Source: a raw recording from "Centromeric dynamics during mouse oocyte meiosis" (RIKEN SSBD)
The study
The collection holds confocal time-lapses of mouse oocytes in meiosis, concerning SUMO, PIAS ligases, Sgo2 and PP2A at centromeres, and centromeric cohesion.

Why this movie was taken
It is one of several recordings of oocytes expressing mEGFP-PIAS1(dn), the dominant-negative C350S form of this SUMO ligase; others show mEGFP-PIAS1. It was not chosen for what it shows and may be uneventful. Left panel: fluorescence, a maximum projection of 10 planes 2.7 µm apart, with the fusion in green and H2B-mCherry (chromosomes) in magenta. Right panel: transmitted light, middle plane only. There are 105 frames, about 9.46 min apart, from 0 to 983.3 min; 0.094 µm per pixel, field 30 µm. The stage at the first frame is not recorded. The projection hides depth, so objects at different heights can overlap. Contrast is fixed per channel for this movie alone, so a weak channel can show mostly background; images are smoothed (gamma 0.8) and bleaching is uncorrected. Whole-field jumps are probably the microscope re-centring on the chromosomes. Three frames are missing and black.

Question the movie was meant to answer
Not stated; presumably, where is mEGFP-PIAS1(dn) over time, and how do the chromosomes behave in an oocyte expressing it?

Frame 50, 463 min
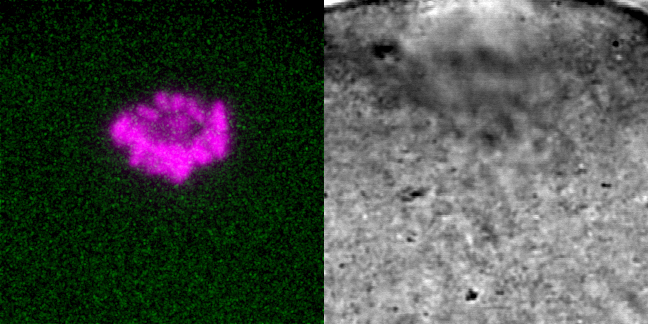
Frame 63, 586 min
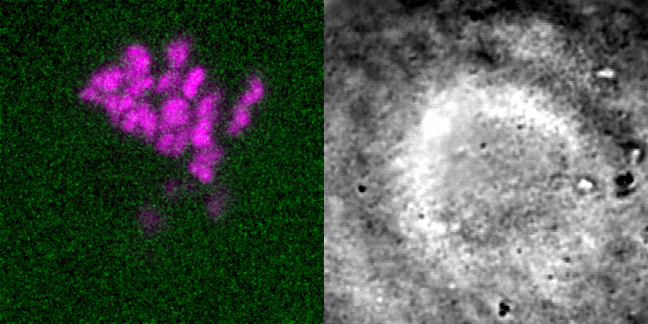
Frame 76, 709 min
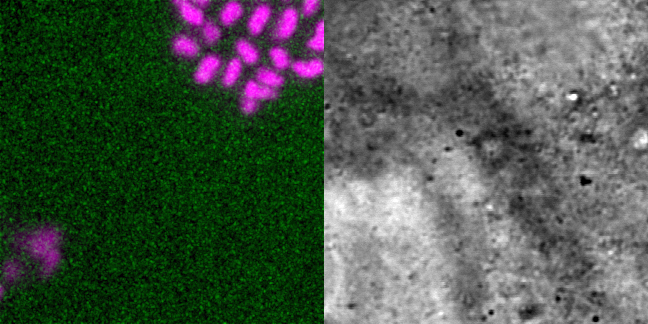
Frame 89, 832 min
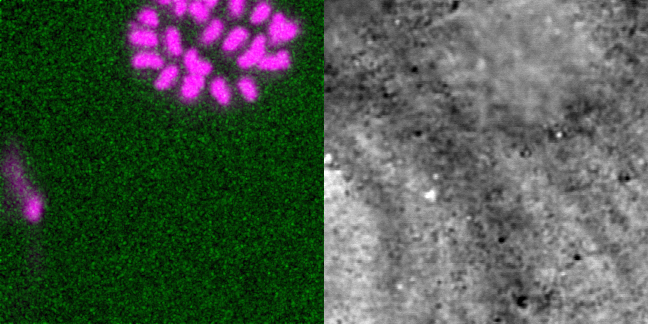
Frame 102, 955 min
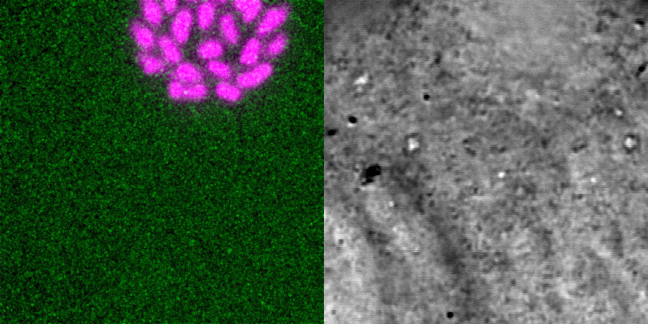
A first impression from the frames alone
MEGFP-PIAS1(dn) never builds the late chromosomal foci reported for the wild-type fusion, although its cytoplasmic pool is visible. From 463 to 983 min the chromosomes carry no mEGFP foci and are no brighter than the surrounding cytoplasm; isolated specks do not persist. My notes record that two sibling oocytes with the wild-type fusion gain bright chromosomal foci from about 460-500 min. The C350S mutant presumably lacks ligase activity. Inference: stable recruitment at the MI-MII transition may need catalysis, an intact RING or a SUMO-dependent self-reinforcing step, not only substrate docking. A lower expression level or different display scaling could also hide weak binding.

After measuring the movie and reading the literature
Mutant PIAS1 does not gather on oocyte chromosomes
In three of three mouse oocytes examined, normal PIAS1 (an enzyme that attaches the small protein SUMO to others) gathered on chromosomes and formed bright spots, while in three of three others a mutant form presumed inactive showed no gathering above the detection limit.

What cannot be decided here comes first. No movie tests why the mutant differs: there is no SIM mutant, no folded ligase-dead mutant, no dose control and no single-plane data. Faint mutant foci, below about twice the cytoplasmic level, could also be missed.

PIAS1 attaches SUMO to other proteins. The first reader saw that its C350S form never builds late chromosomal foci. The pixels agree. In 3 of 3 mutant oocytes, chromosomes from frame 50 on are about as bright as their surroundings (median ratios 0.92, 0.98, 1.06) and green does not follow H2B. In 3 of 3 wild-type oocytes the same measures give ratios of 1.9-4.0 and 20-35 spots per frame. An even coating of 20% of the cytoplasmic level would have been noticed.

Contrast differs between movies, so levels were compared through the noise-brightness relation. At low matched level the difference holds for three against three, at the higher level for two mutants against three wild types. The scale assumes equal detector settings, and at the higher level only L13 matches the mutants in stage as well. Low expression is thus unlikely, not excluded.

Two parts of the interpretation change. Foci are not tied to the MI-MII transition: 2 of 3 wild types keep bivalent-like chromosomes with no anaphase in the frames viewed, yet gain foci and, in L1, long threads; 1 of 3 gains them at telophase I. And the deficit is not only late: wild type is mildly enriched in meiosis I and follows chromatin in the germinal vesicle, where the mutant is nearly even. Against this, the mutant shows a slight positive correlation there (up to 0.25), abundant free protein could mask binding, and bleed-through was not tested for the mild early wild-type signal. Single mutant frames also reach ratios of 1.36 and 1.18, without matching H2B.

Maximum projection raises the background and can hide weak mutant binding; wide plane spacing can miss small foci. Neither explains bright foci in all wild types and none in the mutants, processed alike.

The likely explanation is that an intact RING is needed for chromosome association in these oocytes. Catalysis, E2 contact, folding, and trapping on self-made SUMO remain unresolved, and overexpressed active enzyme may exaggerate foci.

File names place both constructs in one supplementary panel, so the source, apparently Ding et al. 2018, probably shows the contrast; it could not be read. The nearest paper opened finds PIAS1 C351A still at PML bodies, opposite to this case.

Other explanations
1. Lower expression or display scaling hides binding: about 0.12. For: display ranges differ about 4-fold and L1's late cytoplasm (0.27-0.39) exceeds any mutant's (up to about 0.18). Against: matched bins and implants. The calibration assumes equal detector settings and has no independent check.
2. Wild-type foci are a product of overexpressed active enzyme that makes chromosomal SUMO, aggregates or threads which trap it: about 0.35, overlapping the loop. For: foci grow with the cytoplasmic pool and without division; threads and no anaphase in L1. Against: milder enrichment at low level and in the germinal vesicle.
3. Misfolded RING or lost binding surface unrelated to catalysis: about 0.3, overlaps the best explanation. C350 is a RING cysteine (established knowledge); no test here.
4. Chromatin-bound mutant masked by abundant free mutant: about 0.1. In the germinal vesicle the H2B-linked amplitude is only about 2-4 times lower than wild type in absolute units (my arithmetic), so masking is open there; less likely after breakdown.
5. mCherry bleed-through as wild-type green: under 0.05 for foci and threads, which do not match H2B; untested for the early even ratio of about 1.3, so the early wild-type enrichment is less secure than the foci.
6. Focus, projection or thickness: under 0.05 for the presence/absence of bright foci; they do set the 10-15% uncertainty of ratios near 1.

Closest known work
Nearest opened: PMC4907222 (passages): catalytically inactive eYFP-PIAS1 C351A still localises to PML bodies in human fibroblasts; a further SIM mutation abolishes it. Same: localisation of PIAS1 with a mutated RING cysteine. Differs: interphase human cells, PML bodies, alanine not serine, and the opposite result. Left as new relative to it: the RING-cysteine mutant failing to gather on mouse oocyte chromosomes (3 of 3 oocytes), and wild-type foci forming without anaphase I (2 of 3), unless the unread source already reports them.
PMC5222697 (passages): worm oocytes; GEI-17/PIAS in the ring complex, auto-sumoylation, SUMO-SIM network. Differs: species and structure; no ligase-dead localisation in passages read.
PMC12436617 (passages): cites Ding 2018 for SUMO/PIAS in pericentromeric cohesin maintenance, targets unknown.
PMC1762334 (passages): human PIAS-gamma depletion mislocalises topoisomerase II; no ligase-dead PIAS localisation in passages seen.
PMC4268692 (abstract only): metaphase chromatin SUMO in worms needs UBC-9 and GEI-17.
PMC4049815 (abstract only): necdin promotes PIAS1 degradation; bears on protein level only.

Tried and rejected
Raw brightness across movies: rejected, contrast is per movie; replaced by noise calibration. Ratio alone: rejected for L18 and L25 near cell edges, so correlation and spot counts were added. Narrow implants (sigma 2.5 px) were found at only 0.11-0.19 of sites at one cytoplasmic level; wider ones (sigma 4 px) were then tested at four strengths. A check returned nothing and was rerun as a check. Foci as a marker of the MI-MII transition: rejected by L1 and L7. Germinal-vesicle core/ring ratios (1.2-1.8 in mutants) not used, since they mostly compare nucleus with outside.

